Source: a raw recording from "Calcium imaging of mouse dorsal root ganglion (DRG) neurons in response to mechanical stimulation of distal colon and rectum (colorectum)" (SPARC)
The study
Colorectum, spinal nerves and T12 to S1 ganglia are kept alive ex vivo, still connected, in 32–34°C Krebs solution. The colorectum is distended (15 and 60 mmHg), sheared by fluid flow (20–30 ml/min), then given chemicals, to find which ganglion neurons respond and where they lie.

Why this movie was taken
It is one of many recordings across mice, spinal levels and stimuli. This is the L6 ganglion of a female, 15.5 weeks, saline group; the file name indicates mucosal shear. VGLUT2 sensory neurons express GCaMP6f (brighter when calcium rises); only a small share of a ganglion's neurons serve the colon. Top: widefield fluorescence, reduced in size. Bottom: same field, aligned, each spot's rise over its baseline relative to its surroundings (black none, white 4%), lightly smoothed; it hides field-wide changes, and movement, focus shifts or debris can light it up. Rings or crescents during shifts are probably dust. 175 frames, 0 to 34.8 s, one kept in 12 of 2100, so brief events can be missed. The record's frame rate and pixel size do not fit this file; scale and stimulus onset are not recorded.

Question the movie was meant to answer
Does any neuron in this ganglion change its calcium signal during colorectal mucosal shear, and if so, which, when and for how long?

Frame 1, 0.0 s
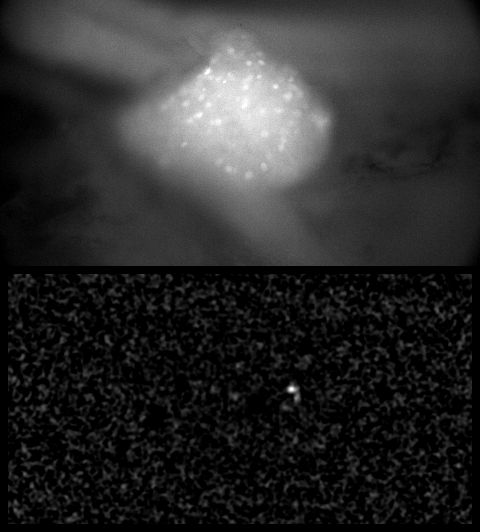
The L6 dorsal root ganglion holds the cell bodies of sensory neurons whose single axon splits, one branch running to peripheral tissue and the other to the spinal cord. Fewer than a tenth of them serve the colorectum, mainly through the pelvic nerve; most serve skin, muscle and other organs. When flow shears the mucosa, mechanosensitive endings may depolarise and fire. Spikes that invade the cell body open voltage-gated calcium channels, and GCaMP6f brightens quickly. In this kind of ganglion preparation one spike usually adds more than 3% and the signal returns to baseline in 1–2 s, so spikes can be told apart up to about 4 per second and merge into a plateau above that (PMC6513768). The experiment asks which cell bodies receive such spikes.

Dozens of VGLUT2 neurons stand out as discrete bright bodies above a hazy glow from deeper cells and fibres, with nerve trunks entering the tissue. Their steady brightness mostly reflects reporter amount, depth and resting calcium, so bright cells are not necessarily active.

Nearly all are near baseline, but one spot on the flank of the ganglion opposite its tapered side is already raised, by about 3%, with a weaker tail beside it. It is probably a neuron with elevated calcium, the tail being a neighbour or part of the same cell. With stimulus onset not recorded, this could be spontaneous firing or a response already under way; its time course should help decide.

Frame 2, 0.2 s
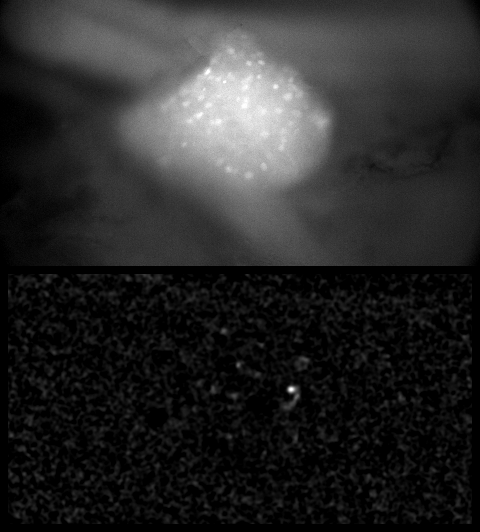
The flank neuron keeps its signal raised across this 0.2 s. That is too short to separate continued firing from the slow tail of one burst, because the cell body takes a second or more to pump the calcium out. The compact spot stays in place at about the same strength, so there is still no sign of an onset or a recovery.

The tail now reads as a curved arc with two centres a little over a cell body apart, the nearer one already losing strength. It may therefore be two neighbouring neurons, blurred together by depth, rather than one process or a crescent of dust. A faint ring closer to the tapered side is more likely dust.

A small spot near the narrow upper end goes from nothing to clear in this one step. An onset that fast in one cell-sized place suits a neuron that has just fired. The ganglion moves by less than 2% of a cell body's width at the same time, so a tissue shift is a poor explanation. With only two frames, the fall that should follow a spike is still to be seen.

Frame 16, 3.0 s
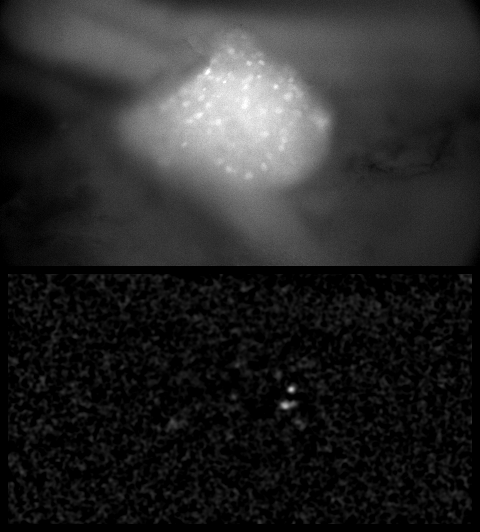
Several neurons fire one after another here, each in its own place. Near the narrow upper end, one cell rises within about 0.8 s to a peak at 1.2 s and then fades over nearly 2 s, while a smaller one beside it gives two separate pulses, near 0.4 and 1.9 s. On the flank, a cell next to the raised one jumps up by 2.4 s and has lost half of that by 3.0 s. Quick rise and slower fall are what spikes look like through GCaMP6f: calcium enters within milliseconds and is pumped out over a second or so.

The arc also resolves. It weakens by 2.0 s, then a round, cell-sized spot climbs out of it between 2.2 and 2.8 s, a rise of about 5% in the raw fluorescence. A second neuron beside the candidate has most likely started to fire.

The candidate flank neuron stays raised in the same place for the whole interval, dipping by about a third at 2.8 s. GCaMP6f would largely have faded after one brief burst, so this cell is probably firing repeatedly. The pulses peak at different times while the ganglion stays nearly still, which argues against a shared movement.

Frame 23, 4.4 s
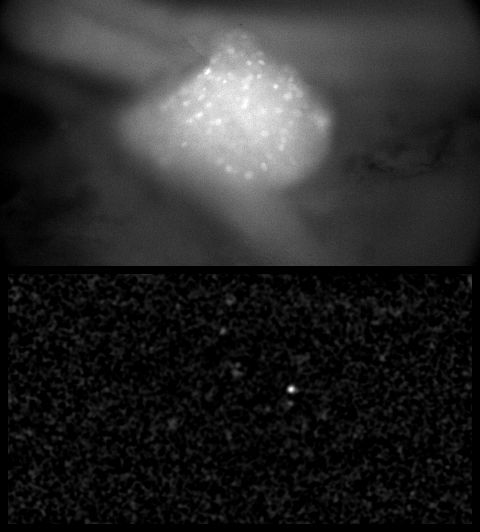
The neighbour that fired at the end of the last interval now recovers in place: its signal halves in about 0.6 s and is near its earlier level by 4.4 s. Together with its abrupt rise, this is the time course expected when a cell body clears the calcium from one spike or a short burst. It fades as a slightly elongated patch because a second, weaker source lies beside it, so its shape is no reason to call it movement.

The candidate flank neuron shows no recovery after more than 4 s and brightens by about a quarter. Renewed firing is adding calcium faster than the cell pumps it out. The two signals move in opposite directions, which fits separate cells.

The small neuron near the narrow upper end pulses again, rising from 3.8 s to a peak at 4.2 s, its third pulse since the start. It has kept a spacing of roughly one to two and a half seconds, as a slowly and irregularly firing afferent would. The candidate's own rise is gradual and does not follow these pulses, so nothing ties the two together. None of this can yet be called shear-evoked, since these cells were active from the first frames.

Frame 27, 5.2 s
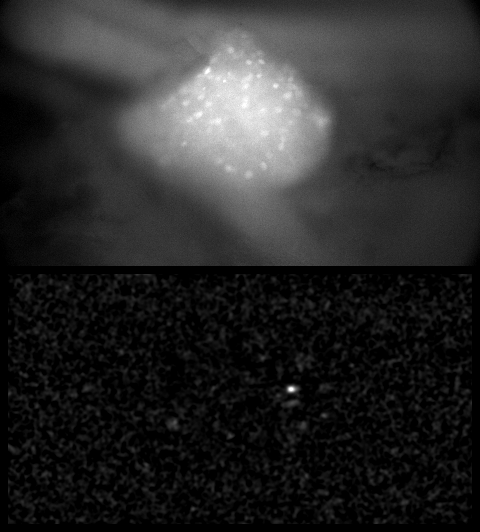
The whole preparation makes one small, abrupt step between about 4.4 and 4.6 s and then holds its new position. The step is about a tenth of a cell body's width and debris outside the ganglion moves nearly as far. Another shear recording of this ganglion shows the same step at 4.8 s, and two distension recordings show no such lasting step, so it probably marks the moment the luminal flow is switched on. That is an inference, because stimulus timing was not recorded.

The neurons' signals do not step with it. The candidate flank neuron continues its gradual climb, ending somewhat brighter than at 4.4 s, so its signal is not made by the tissue's position. After just over 5 s, spiking must still be keeping pace with calcium clearance, as expected of a slowly adapting or spontaneously active afferent. It was raised before the step, so flow did not start it.

The small neuron near the narrow upper end simply finishes the decay of the pulse that peaked at 4.2 s. A neuron at the upper flank begins a pulse at 5.2 s. The neighbour beside the candidate stays weakly raised. No cell yet shows a strong response to the probable flow onset.

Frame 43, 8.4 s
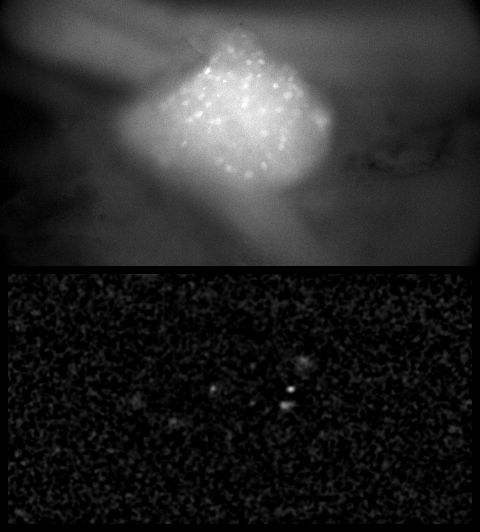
The flank neuron starts to recover. It holds its highest level to about 7.0 s, then declines smoothly by some 40% by 8.4 s. Spiking has probably slowed enough for the pumps to gain on calcium entry.

The neighbour that fired near 2.6 s fires again at 8.2–8.4 s, in the same place and with the same steep rise. Its timing next to the candidate's decline is probably chance, since the decline began more than a second earlier. The ganglion holds its position to within about 2% of a cell body's width and the cell bodies keep the same overall sharpness, so movement or refocusing cannot account for either change.

A small cell body in mid-ganglion, beside a much brighter one, gains signal steadily from about 4.4 s and approaches a plateau by 8.4 s. A climb this smooth suits either spikes too frequent to resolve or a slow change in resting calcium, and it begins at the probable start of flow. That timing makes it worth following.

Other neurons pulse singly: the small one near the narrow upper end at 5.6 and 7.6 s, one at the upper flank at 5.4 and 7.2 s, and a deeper one, silent until now, at 6.6–6.8 s and again at 8.2 s.

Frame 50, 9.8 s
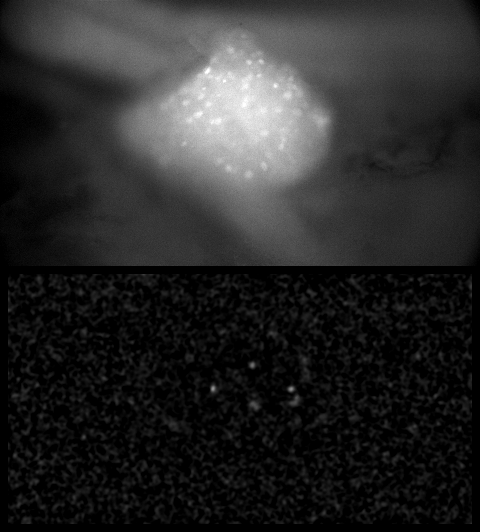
The flank neuron's recovery is interrupted and then resumes. It regains some signal by 8.8 s and falls to its lowest level so far by 9.8 s. A short extra burst on top of a falling spike rate would do this: calcium is topped up once and then cleared over about a second.

The arc around it is two neurons trading activity. The one that fired at 8.4 s decays in place to almost nothing by 9.8 s, while another on the candidate's outer side rises between 8.8 and 9.4 s. Seen at low resolution, the hand-over looks like a bar bending into an arc, but each source stays where it is.

The mid-ganglion cell holds its place and reaches a plateau. The deeper neuron pulses again at 9.6 s, and another nearer the centre fires at 9.6–9.8 s; both rise within half a second. The small neuron near the narrow upper end gives its next pulse at 9.2 s. These onsets are staggered and far apart, with the ganglion otherwise still, as expected of neurons that rarely synapse on one another and fire independently. A broader patch at the upper flank peaks near 8.8 s and fades; it is too diffuse to assign to one cell.

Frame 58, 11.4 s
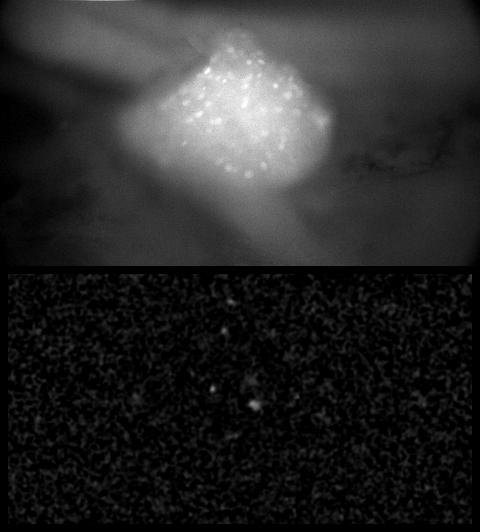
The flank neuron loses calcium almost completely for the first time, fading steadily until it barely stands out at 11.4 s. Counted from 7 s, its fall has taken more than 4 s, far slower than GCaMP6f needs after a single spike, so the cell probably slowed its firing gradually rather than stopping at once. The neuron on its outer side keeps a weaker, wavering signal, so the two are not fading as one.

The deeper neuron loads calcium in steps. Its signal drops by 10.2–10.4 s, rises at 10.6 s and again to its highest level at 11.4 s. Such a staircase is expected when spikes arrive before the previous calcium has been cleared, which in these cell bodies takes 1–2 s (PMC6513768). It was silent before the probable start of flow, which makes it the cell to watch, though a delayed spontaneous start is equally possible.

The mid-ganglion cell stays compact and nearly steady. Pulses continue in the small neuron near the narrow upper end and in another above it, both near 11.2 s, and in the inner upper-flank neuron at 10.6 s. Focus and position do not change measurably, so these are best read as low-rate firing in several cells.

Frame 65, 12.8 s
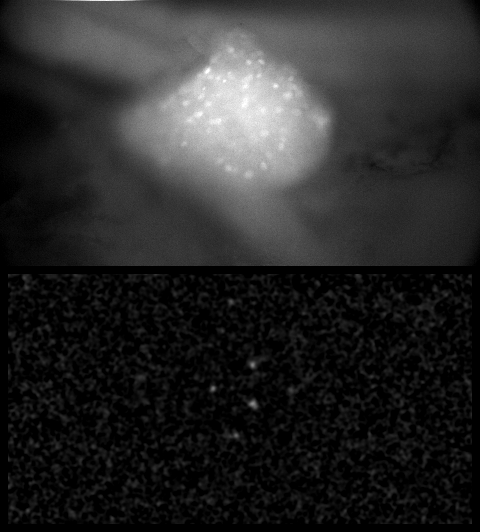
The deeper neuron keeps firing. Its signal dips to 12.4 s and recovers by 12.8 s, never reaching baseline, so spikes are arriving roughly every second or two and topping up the calcium before the pumps finish. Slight changes in its outline probably come from a weaker source beside it.

A neuron nearer the centre fires at 12.4–12.8 s, rising from nothing in about half a second. It was last active near 9.8 s in the same place, so this is a second discharge of one cell rather than a new one. The small neuron near the narrow upper end pulses at 12.2 s and the inner upper-flank neuron at 12.0 s.

The flank neuron stays near baseline for most of the interval, then begins a small new rise at 12.6–12.8 s. Its long bout of activity has ended, but the cell is not silent.

The mid-ganglion cell remains compact and nearly steady. It shows no individual pulses, so either its spikes are too frequent to resolve or its calcium is raised by something slower. The ganglion is motionless and its cell bodies are no crisper, so refocusing does not explain the new onsets.

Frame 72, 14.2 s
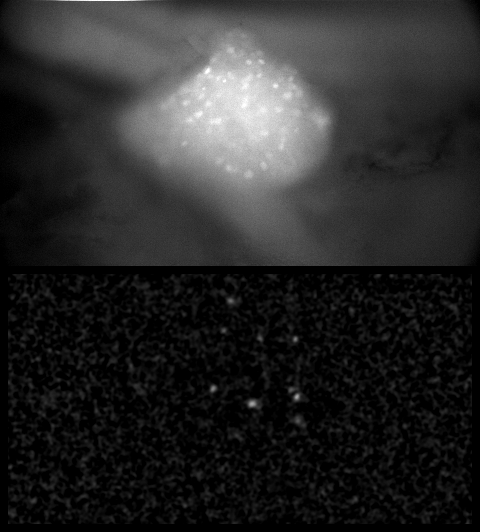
More neurons toward the flank opposite the taper start firing within about a second, so this is the busiest stretch so far. An outer upper-flank neuron, almost silent until now, rises from 12.8 s and is clear by 13.6 s. The cell on the outer side of the flank neuron climbs from baseline at 13.0 s to a strong signal at 14.2 s, and the flank neuron itself adds two small pulses. The inner upper-flank neuron loads in steps, and the small neuron near the narrow upper end pulses at 14.2 s.

These rises are staggered and have different shapes, while the ganglion stays within 2% of a cell body's width and keeps its focus, so they are better read as separate cells than as movement. Whether flow recruits them is another matter. They begin some 8 s after its probable onset, and the same places are also active in distension recordings of this ganglion, so they may be spontaneously active or serve other organs.

The neuron nearer the centre clears its calcium, halving in about half a second, a good example of a decay in place. The deeper neuron dips and reloads to its highest level yet. The mid-ganglion cell barely changes.

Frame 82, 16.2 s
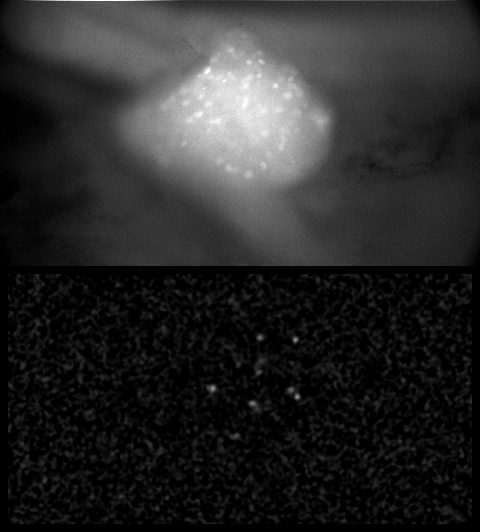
Each active neuron passes through a trough near 15.0–15.6 s and then fires again, which looks like a shared dip but is not one. The outer flank neighbour is lowest at 15.0 s, the deeper neuron at 15.2 s, the inner upper-flank neuron at 15.4 s and the outer one at 15.6 s, and each rebounds in its own time. Cells that each fire about every second and a half will often pause close together by chance. Sensory neurons rarely synapse on one another, and across the active sites the changes are no more synchronous than chance would give.

The flank neuron resumes modest firing, overtaking its neighbour at 14.8 s and peaking near 15.8 s. The two stay in fixed, adjacent places and rise and fall separately, as two cell bodies should.

The mid-ganglion cell persists throughout. It looks broader at 16.2 s because a second source is brightening beside it, about two-thirds of a cell body's width toward the taper. This could be a neighbouring neuron beginning to load calcium or another part of the same cell. The ganglion itself is not shifting, so displacement does not account for it.

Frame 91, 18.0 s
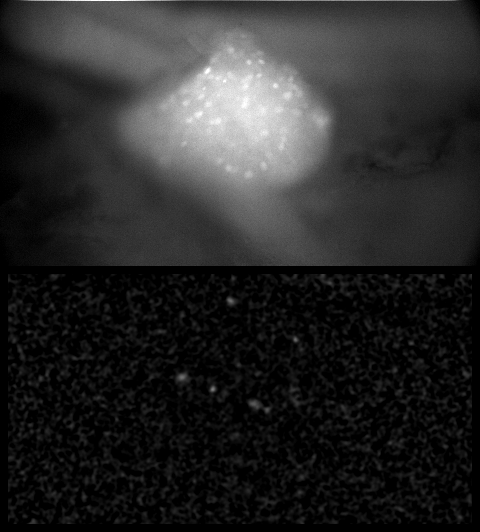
A neuron toward the tapered side switches on. After silence it gives a first small pulse at 16.6 s and then a stronger one that climbs from 17.2 to 17.8 s and holds at 18.0 s. Two rises in quick succession, the second starting before the first has cleared, suit a spike train adding calcium faster than the cell removes it. No distinct cell body stands out there in the raw view, so the cell probably lies a little deeper.

Other neurons keep their own patterns. The outer upper-flank cell drops at 16.8 s, peaks again at 17.4 s and declines. A neuron near the centre fires once at 16.8–17.0 s, about four seconds after its last discharge. The pair on the flank fades unevenly, the outer one to a low level and the flank neuron with one more small pulse at 17.8–18.0 s. The deeper neuron pulses at 17.4 s, with a weak patch beside it. Such mixed gains and losses are what independent low-rate firing gives, and the ganglion is not moving while they happen.

The mid-ganglion cell stays in place as the source beside it subsides. The tapered-side neuron starts about 12 s after the probable start of flow, too late to tie it to shear on timing alone.

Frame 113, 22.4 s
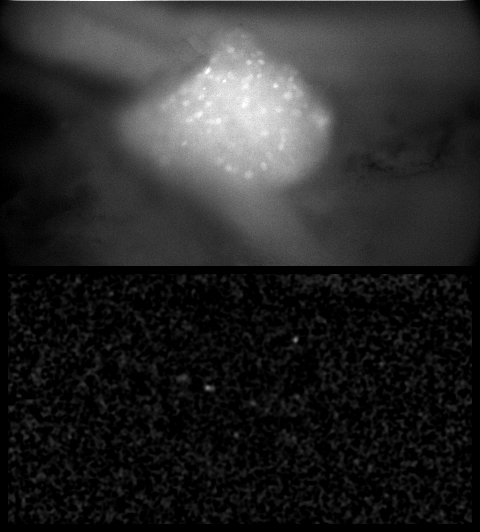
Several neurons fire slowly and regularly, each at its own pace. The one toward the tapered side pulses at about 19.2 and 20.8 s on a raised base and then declines to 22.4 s. The outer upper-flank neuron peaks near 18.6, 20.2 and 21.6 s and the inner one near 19.6 and 21.0 s. They seem to trade places because two cells with similar spacing are out of step, not because the tissue sways: over these 4 s the ganglion stays within about 2% of a cell body's width.

The deeper neuron clears nearly all its calcium by 18.6 s, fires again at 19.4 s, reaches its highest level at 21.4 s and loses most of that by 22.4 s. Rise and fall in one fixed place, with a fall over about a second, is how GCaMP6f follows spikes in these cell bodies.

The mid-ganglion cell loses its plateau, fading slowly from about 18 s to weak by 22.0 s. The signal seen at 22.4 s comes mainly from the adjacent source toward the taper, which has been climbing since about 21.4 s. The offset is about two-thirds of a cell body's width, far more than the tissue moves, so this is a second source becoming active rather than the first one displaced.

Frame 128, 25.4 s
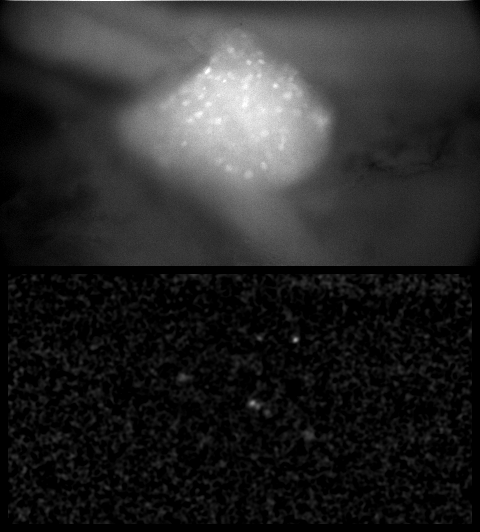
The source beside the mid-ganglion cell completes a slow rise and fall in place: it peaks near 23.2 s, shrinks steadily and is gone by 25.4 s. Clearing over about 2 s is slow for a single spike, so firing probably tapered off, or a large calcium load was pumped out. The original mid-ganglion cell has already returned to baseline by about 24.2 s.

The spot nearer the centre that gains strength as this one falls is the deeper neuron again, in the place it has held since 6.6 s. It pulses at 23.4, 24.4 and 25.2 s, so it is neither new nor taking over from the fading source. The cell nearer the middle that last fired near 17 s discharges once more at 23.4–23.8 s.

The upper spots that come and go are repeated pulses: the small neuron near the narrow upper end at 22.8 and 24.0 s, and the outer upper-flank neuron at 22.6, 23.8 and 25.4 s. The tapered-side neuron fires again by 24.8 s. A broader, softer signal emerges near the lower flank from about 23 s and stays; it is too diffuse to place on one cell body. The ganglion remains still, so sway does not explain these changes.

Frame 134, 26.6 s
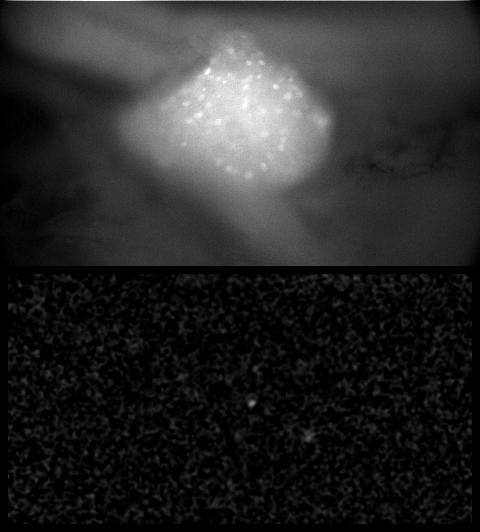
The preparation steps back at 26.4–26.6 s, close to where it lay at the start, again as one abrupt whole-field move of about a tenth of a cell body's width. It comes 22 s after the first step. Two other shear recordings of this ganglion show a matching pair of steps, also 22 s apart, and two distension recordings show none, so the pair most likely brackets the period of flow. On that inference the flow stops here.

The deeper neuron fires on through the step. It dips at 25.8 s, reloads by 26.2 s and is still raised at 26.6 s, as spikes go on replacing what the pumps remove. Its signal does not change with position, which supports calcium, and it has now been active for most of the probable flow period.

Three upper neurons end their pulses in staggered order, the outermost falling first and the one near the narrow upper end peaking at 26.0 s. Their declines began before the step, so it did not cause them; whether the end of flow matters will show only if they stay quiet. The broad patch near the lower flank also persists. Its swings partly resemble the deeper neuron's, but two cells firing at similar intervals would do this by chance.

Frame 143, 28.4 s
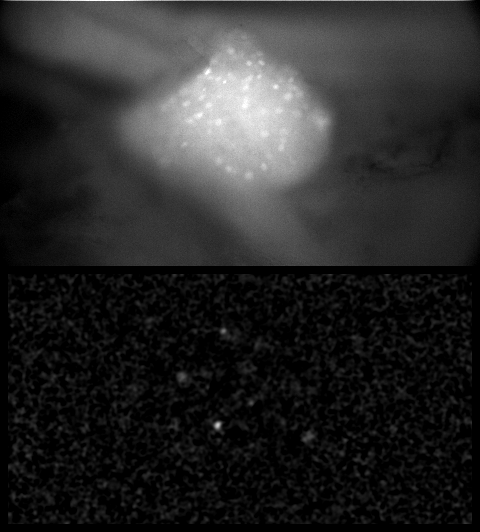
A neuron at the margin opposite the narrow upper end begins to load calcium, the cleanest onset so far. Its signal leaves baseline near 27.2 s and climbs smoothly to 28.4 s. A rise over about a second suits repeated spikes adding calcium faster than the pumps remove it. The rise coincides with a cell body, which itself brightens by a few per cent. The neighbouring cell bodies along the same margin change by less than 1%, so refocusing is unlikely. Tissue position is not the cause either: the ganglion lay in almost the same place before 4.4 s without this signal.

The onset comes well under a second after the step that probably marks the end of flow. It could be an off-response, or a response to something that follows flow, such as gut movement or emptying, but one event with inferred timing cannot separate these from a spontaneous start.

The deeper neuron falls by 27.6 s, gives one more pulse at 28.0 s and fades, about 1.5 s after the probable end of flow. The tapered-side neuron peaks at 27.6–27.8 s and the small neuron near the narrow upper end pulses at 28.4 s. A faint ring at 27.8 s is probably dust.

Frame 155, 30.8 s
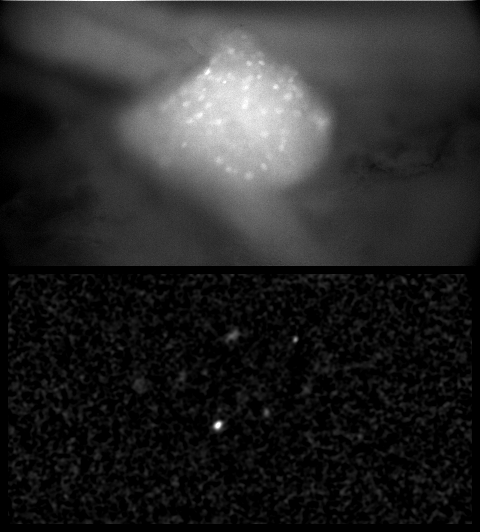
The margin neuron loads calcium in two stages. Its signal holds on a plateau from 28.4 to 29.2 s, climbs again from 29.4 s and is strongest at 30.8 s, more than 3 s after it emerged. One brief burst would largely have cleared by now, so firing has probably continued and then accelerated, as in a slowly adapting or spontaneously active afferent. The neighbouring cell bodies along the same margin show no rise, which argues against a shared shift or refocusing. There is no decay yet.

The tapered-side neuron fires again at 28.6–28.8 s and then clears over about 2 s in place. No distinct cell body stands out there, probably because the cell lies deeper; the same place pulses in other recordings of this ganglion, which favours a real neuron. The neuron near the centre fires at 29.4–29.6 s and the outer upper-flank neuron near 29.0 and from 30.2 s. A softer patch settles in near the narrow upper end; it is too diffuse to assign.

The deeper neuron is now silent. It was quiet before the first step and has stopped within about 2 s of the second, so of all these cells its firing matches the probable flow period best. The margin neuron does the opposite.

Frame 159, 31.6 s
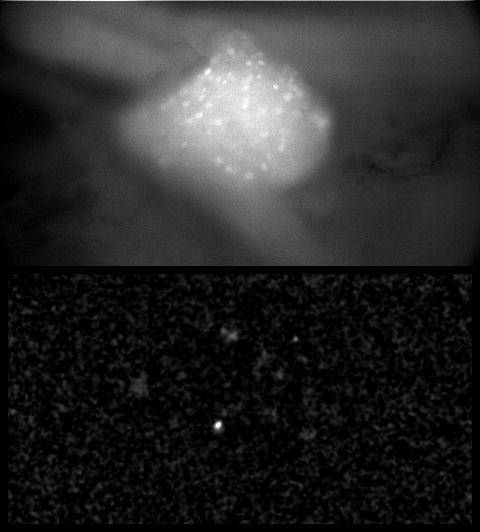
The margin neuron is probably still firing enough to balance calcium clearance. Its signal stays compact and strong for the whole 0.8 s, about 4 s after it emerged, losing only some 5%. GCaMP6f would have faded over this time after one short burst.

Two other neurons fire within this interval. One inside the flank jumps from baseline to a clear signal by 31.2–31.4 s and begins to fall; it is in the same place as a cell that fired once near 2.4 s, so this neuron discharges rarely. The small neuron near the narrow upper end rises just as steeply to a peak at 31.4 s, its first pulse for about 3 s. Their near-coincidence is probably chance, because the other active cells do not change with them.

The outer upper-flank neuron dims in place from 31.0 s at a rate that suits calcium clearance, as after its earlier pulses. The tissue drifts only slowly and by a tiny fraction of a cell body here, so movement does not explain these separate changes. The margin neuron's steadiness through them favours real calcium, but no link to shear is shown, since flow had probably ended before it began.

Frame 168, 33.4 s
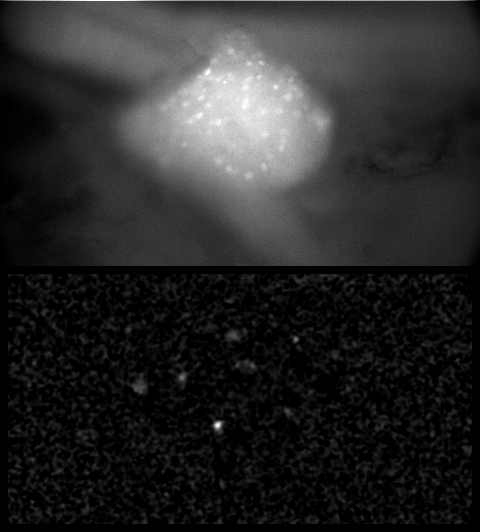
The margin neuron probably keeps firing, because its signal stays raised in place for more than 6 s after it emerged. It dips by about a tenth to 32.6 s, partly recovers by 33.0 s and dips again. Spikes are still replacing most of what the pumps remove, as in a slowly adapting or spontaneously active afferent.

Other neurons give single pulses in staggered order. The deeper neuron, quiet since about 29 s, fires once at 32.2–32.6 s, so its activity is not confined to the probable flow period. The neuron near the centre fires at 32.8–33.0 s. The outer upper-flank neuron clears to baseline by 32.8 s and fires again at 33.2–33.4 s, and the tapered-side neuron does so from 33.0 s. Each rises within about half a second at a site where it has pulsed before, so repeated firing explains them better than movement.

A patch farther toward the taper has grown slowly and is now distinct. It is a separate, softer source from the tapered-side neuron that decayed after 28.8 s; a deep or out-of-focus cell, or a slow change in background, could produce it. The margin neuron has the strongest signal, but it has no proven link to shear.

